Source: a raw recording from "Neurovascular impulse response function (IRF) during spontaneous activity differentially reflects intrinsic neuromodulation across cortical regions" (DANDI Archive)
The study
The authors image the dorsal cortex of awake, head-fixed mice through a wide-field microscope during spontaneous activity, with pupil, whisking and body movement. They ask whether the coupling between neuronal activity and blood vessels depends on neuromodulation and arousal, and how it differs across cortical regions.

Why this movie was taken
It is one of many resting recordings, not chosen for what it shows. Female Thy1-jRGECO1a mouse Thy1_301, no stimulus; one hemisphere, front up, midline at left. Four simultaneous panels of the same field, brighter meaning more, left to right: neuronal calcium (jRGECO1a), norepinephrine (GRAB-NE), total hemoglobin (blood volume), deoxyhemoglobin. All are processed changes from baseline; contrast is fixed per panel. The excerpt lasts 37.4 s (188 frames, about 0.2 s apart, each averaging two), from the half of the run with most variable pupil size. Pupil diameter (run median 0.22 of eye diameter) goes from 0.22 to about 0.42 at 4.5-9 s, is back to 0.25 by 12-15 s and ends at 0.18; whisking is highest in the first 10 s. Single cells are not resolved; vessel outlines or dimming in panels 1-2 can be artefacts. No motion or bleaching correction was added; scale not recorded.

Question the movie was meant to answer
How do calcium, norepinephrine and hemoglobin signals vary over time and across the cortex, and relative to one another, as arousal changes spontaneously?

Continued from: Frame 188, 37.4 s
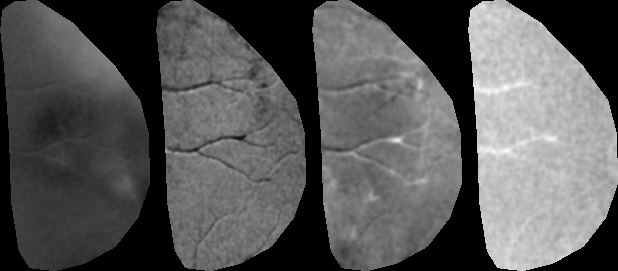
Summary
Neurons, noradrenergic axons and arousal probably set arteriolar tone together in this hemisphere. Active neurons usually promote dilation about a second later, while norepinephrine can constrict vessels. Sensorimotor neurons burst at 0.6 and 1.6 s, then stayed active from about 2 to 8.4 s, with peaks at 3.8 and 6.6 s. Blood volume rose widely until about 4.6 s and deoxyhemoglobin fell. As the pupil neared its widest, blood left anterior and posterior cortex (5-7 s) but stayed higher over the active region, where it refilled about 0.8 s after the 6.6 s burst, as if local dilation opposed wider constriction.

Activity collapsed at 8.6-9.2 s, followed by central blood loss. As arousal fell, sensorimotor neurons repeatedly went quiet, and the hemisphere alternated between constriction and refilling, with troughs near 12.4, 17, 22, 26, 29.8, 33.5 and 36 s. Constriction often began before or together with neuronal silence, and refilling often ran while these neurons were quiet, sometimes after a brief calcium rise. Deoxyhemoglobin typically rose during constriction, peaked early in refilling, then cleared from tissue before the large veins. A shared drive on vessel tone probably dominates here.

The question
Largely yes for this one episode. In the first 13 s, sensorimotor blood volume followed calcium with a lag of about 1.0 s and very closely (correlation 0.96). From 16 s on, that relation nearly vanished in sensorimotor cortex; only posterolateral cortex kept a weak one at about 1 s (0.34). Part of this may reflect the much smaller calcium changes. Anterior, lateral and posterior vessels differed in timing. Deoxyhemoglobin was low during arousal and cycled with blood flow later.

GRAB-NE carries two signals. Its fast swings mirror blood volume inversely with no more than about 0.2 s delay and do not lead it, which fits light absorption rather than release driving constriction. Hemoglobin absorption is a known confound for such sensors (PMC12119086). Once blood is allowed for, a slow hemisphere-wide component remains: it rises from the start, is highest at about 5-8 s, and decays by about 16 s, closely following the pupil (correlation 0.91). The rise rules out bleaching as its only cause. The same relation appears in a second recording of this mouse, but not in one from another mouse with smaller pupil changes. Norepinephrine release during arousal is therefore likely, as expected from noradrenergic axons that are active with pupil dilation (PMC5105162). Its role in the 5-7 s constriction is plausible but unproven.

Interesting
1. Vascular swings recurred every 3-5 s at low arousal (mainly 0.2-0.3 Hz), faster than classic vasomotion near 0.1 Hz (PMC11023696), and anterior arterioles sometimes led lateral ones. Neuronal fluctuations, breathing or blood pressure could entrain vessel tone. The swings are clear; their cause is not. Record respiration and pressure, and test whether silencing cortex or blocking adrenergic receptors changes them.

2. Sensorimotor calcium repeatedly sank below neighbouring cortex (16.6, 25.6, 28.8, 33.0 s) as the pupil shrank. Some of the hemisphere-wide dimming tracks deoxyhemoglobin and may be absorption, but the regional contrast is too local for that. This could be synchronous down-states in drowsiness, or loss of movement drive. I am fairly sure of the dips, unsure of the state. Add electrophysiology and full movement traces.

3. At low arousal, hemisphere-wide calcium was best correlated with blood volume about 0.7 s earlier, as if neurons followed vessels. Absorption of jRGECO1a light, a common input such as brainstem arousal, or the near-periodic cycle itself could produce this order. Confidence is moderate. Repeat with a calcium-insensitive red fluorophore, and with many arousal episodes.

